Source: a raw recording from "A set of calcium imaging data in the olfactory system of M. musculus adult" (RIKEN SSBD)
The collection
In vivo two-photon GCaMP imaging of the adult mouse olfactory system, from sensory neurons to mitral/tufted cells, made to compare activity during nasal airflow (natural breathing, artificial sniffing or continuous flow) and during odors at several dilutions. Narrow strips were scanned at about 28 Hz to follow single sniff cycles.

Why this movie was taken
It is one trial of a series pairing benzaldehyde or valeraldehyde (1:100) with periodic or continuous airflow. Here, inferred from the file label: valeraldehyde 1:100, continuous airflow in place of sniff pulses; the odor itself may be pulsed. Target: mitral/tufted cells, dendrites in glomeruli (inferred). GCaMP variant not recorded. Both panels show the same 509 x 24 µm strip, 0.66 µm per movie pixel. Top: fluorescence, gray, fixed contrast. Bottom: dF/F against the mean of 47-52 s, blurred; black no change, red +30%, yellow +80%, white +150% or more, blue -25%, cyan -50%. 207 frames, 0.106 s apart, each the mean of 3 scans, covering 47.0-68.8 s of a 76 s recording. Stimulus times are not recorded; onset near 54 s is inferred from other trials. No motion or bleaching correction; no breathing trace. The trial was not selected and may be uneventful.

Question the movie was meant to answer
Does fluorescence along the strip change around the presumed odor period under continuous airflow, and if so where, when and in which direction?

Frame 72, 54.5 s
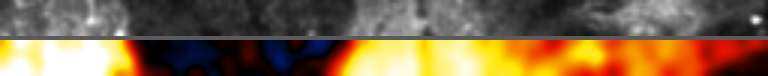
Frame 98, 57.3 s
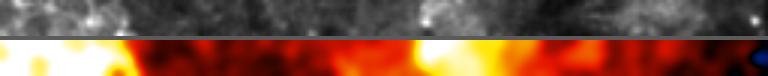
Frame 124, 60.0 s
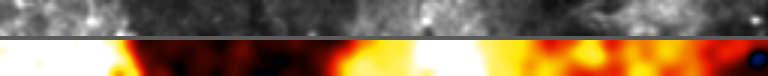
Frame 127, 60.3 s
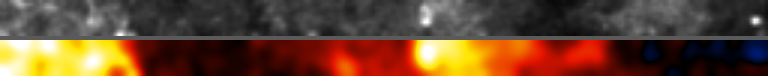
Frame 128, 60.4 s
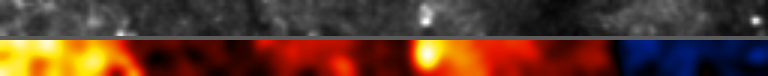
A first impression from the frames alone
The seam structure is recruited late, builds up over the first waves, then outlasts all tufts by seconds. Seen: at 54.5 and 55.0 s the seam is a relatively dark line between two strongly excited territories. By 55.7-56.3 s a compact body there is bright, it stays above 115% through later troughs, and it then fades from about 90% at 61.6 s to about 10% by 67 s. The notes describe the slow decay but not the missing early response. Slow clearance explains the tail and pulse-to-pulse summation, but the weak first response suggests a high threshold, facilitating input or slow calcium entry. Inference: it could be a juxtaglomerular soma between two glomeruli that integrates repeated input, or a nucleus-filled cell with slow indicator kinetics. Its upper lobe fades first and leaves the spot visible before odor, so two elements may overlap.

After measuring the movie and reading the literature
One slow cell body between two glomeruli
In three of three valeraldehyde recordings, one probable cell body squeezed between two odor-processing clusters responds during the first odor wave, brightens over the next few waves, and keeps glowing for several seconds after its neighbours have gone dark.

Cell type, depth and true input per wave could not be tested here: there is no z-stack, label, electrophysiology, single-pulse trial or 28 Hz trace. Everything below concerns one body in one strip, in six trials.

In 3 of 3 valeraldehyde trials a compact body, about 9 by 15 um, brightens on the border between two strongly excited glomeruli. It has the size of a cell body, with a process-like bright band towards the gap-side glomerulus. After the last wave it is the only strong glow in the strip; core and lower part halve in about 2 s, against 0.26-0.36 s in tufts, and fade over some six seconds.

The reader was right about build-up and persistence. The missing early response is mostly a matter of which part one looks at. The lower part is lit within the first wave, reaching about 60% of plateau after leak correction. The dim core, perhaps the nucleus, starts 0.2-0.3 s after the first tuft and reaches only 35-38% in the first wave; much of its uncorrected first peak is light from the tufts.

The named refuting test was run. A slow-decay model with equal gain per wave fits the core with R2 0.98 across three trials and predicts two from the third. With a stricter, fixed leak it still gives 0.94-0.96. It is thus sufficient, but does not exclude additional nonlinearity: first-wave gain is above later gain in most core fits, yet 0.81 in one trial and lower still under a steeper display correction; the decay constant ranges from 2.6 to 4.9 s and the tail is not purely exponential. Saturation could hide facilitation.

A focus shift is unlikely, since the resting spot returns to its place and the reference spot moves about a pixel. Averaging and smoothing cannot create a tail of seconds; clipping affects the lower lobe only.

In 3 of 3 benzaldehyde trials the aligned core hardly responds although the gap-side glomerulus is active, below the model's prediction. Shifted ROIs reach the predicted level at one corner, towards the active process, so small shifts or a depth difference may contribute. What drives the cell is open: threshold, joint input, or another parent glomerulus.

The nearest paper opened, PMC4219419, already reports slow, heterogeneous rise and decay in single glomerular-layer cells and higher interneuron thresholds. What remains is one clear, repeated example with wave-by-wave build-up and an unresolved odor dependence. The source paper was not found or readable.

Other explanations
1) High threshold, facilitation or slow calcium entry in addition to slow decay: not needed for the fit, but core first-wave gain depends on leak and display correction (0.38-1.89 over all core fits), saturation could hide facilitation, and silence in benzaldehyde would suit a threshold. About 0.2; late recruitment by whole waves about 0.03. 2) Focus or motion shift at odor onset: seam centroid is 422.6, 22.2 before and 422.6, 22.2 after, reference spot drifts at most about 1.1 px, 3 of 3 trials repeat; against that, there is no z-stack and the reference spot does drift. 0.04. 3) Slow nuclear calcium: the dim core that starts last and has the smallest first wave (0.35-0.38 of plateau) fits a nucleus; equal tail constants of core and lower part in this movie do not require it. About 0.35 as a contributor. 4) Two elements, a resting bright spot and a responding body: the spot is visible at rest in 6 of 6 movies and in benzaldehyde while the body is dim. About 0.5, compatible with the best explanation. 5) Light from neighbouring tufts: explains most of the core's uncorrected first peak and much ripple, but not the tail, when both tufts are near or below baseline. 0.02 for the tail.

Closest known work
Nearest: PMC4219419 (opened in passages). Same: in vivo single glomerular-layer cells beside tufted cells; interneuron decays slow and heterogeneous, some responses to 15 s odor with slow rise and slow decay, higher activation thresholds in interneurons. Different: GCaMP3/5 population data, no wave-by-wave account of a cell between two glomeruli. Left as new: one example of wave-by-wave build-up at a border cell and its odor dependence, not a new kind of response. PMC6597857 (opened in passages): artificial inhalation at 0.25 Hz, soma and neuropil compared, somata of one glomerulus differ in peak time and duration; its spacing is much longer than the 0.6 s waves here. PMC3578271 (opened in passages): responding juxtaglomerular cells lie within 20 um of a glomerulus of the same specificity; here the body does not follow its active neighbour in benzaldehyde. PMC6397951 (opened in passages): juxtaglomerular onsets spread over about 150 ms, tighter within a glomerulus; no train summation in the passages read. PMC9699699 (opened in passages): nucleus-filled GCaMP neurons behave abnormally in cortex; general support for the nuclear rival only. PMC8275716 (opened in passages): mitral/tufted calcium outlasts electrical signals, by photometry.

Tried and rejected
Late recruitment by whole waves: rejected, though the core lags by 0.2-0.3 s. Upper lobe fading first: not supported. Focus shift: unlikely. My earlier claim that first-wave gain is equal or larger throughout: withdrawn for the core, because 110 gives 0.81 and the ratio depends on leak and display correction. My earlier claim that all parts start with the tufts: narrowed, because uncorrected onsets contain leak. Left, product and minimum drives: R2 0.90 in valeraldehyde. Could processing have produced the result? 3-scan averaging (0.106 s) and smoothing can blur onset by a frame and mix edges but cannot make a tail of seconds; the 4 um blur of the dF/F panel was not used; the fixed display contrast clips 7-9% of the lower lobe (none of the core) and hides the black level, which affects gains and decay constants; the excerpt ends at 68.8 s, with the core near baseline (+0.017 after 66.5 s in this movie). A check gave no output and was rewritten; a check stopped with an error on the last region of movie 110.

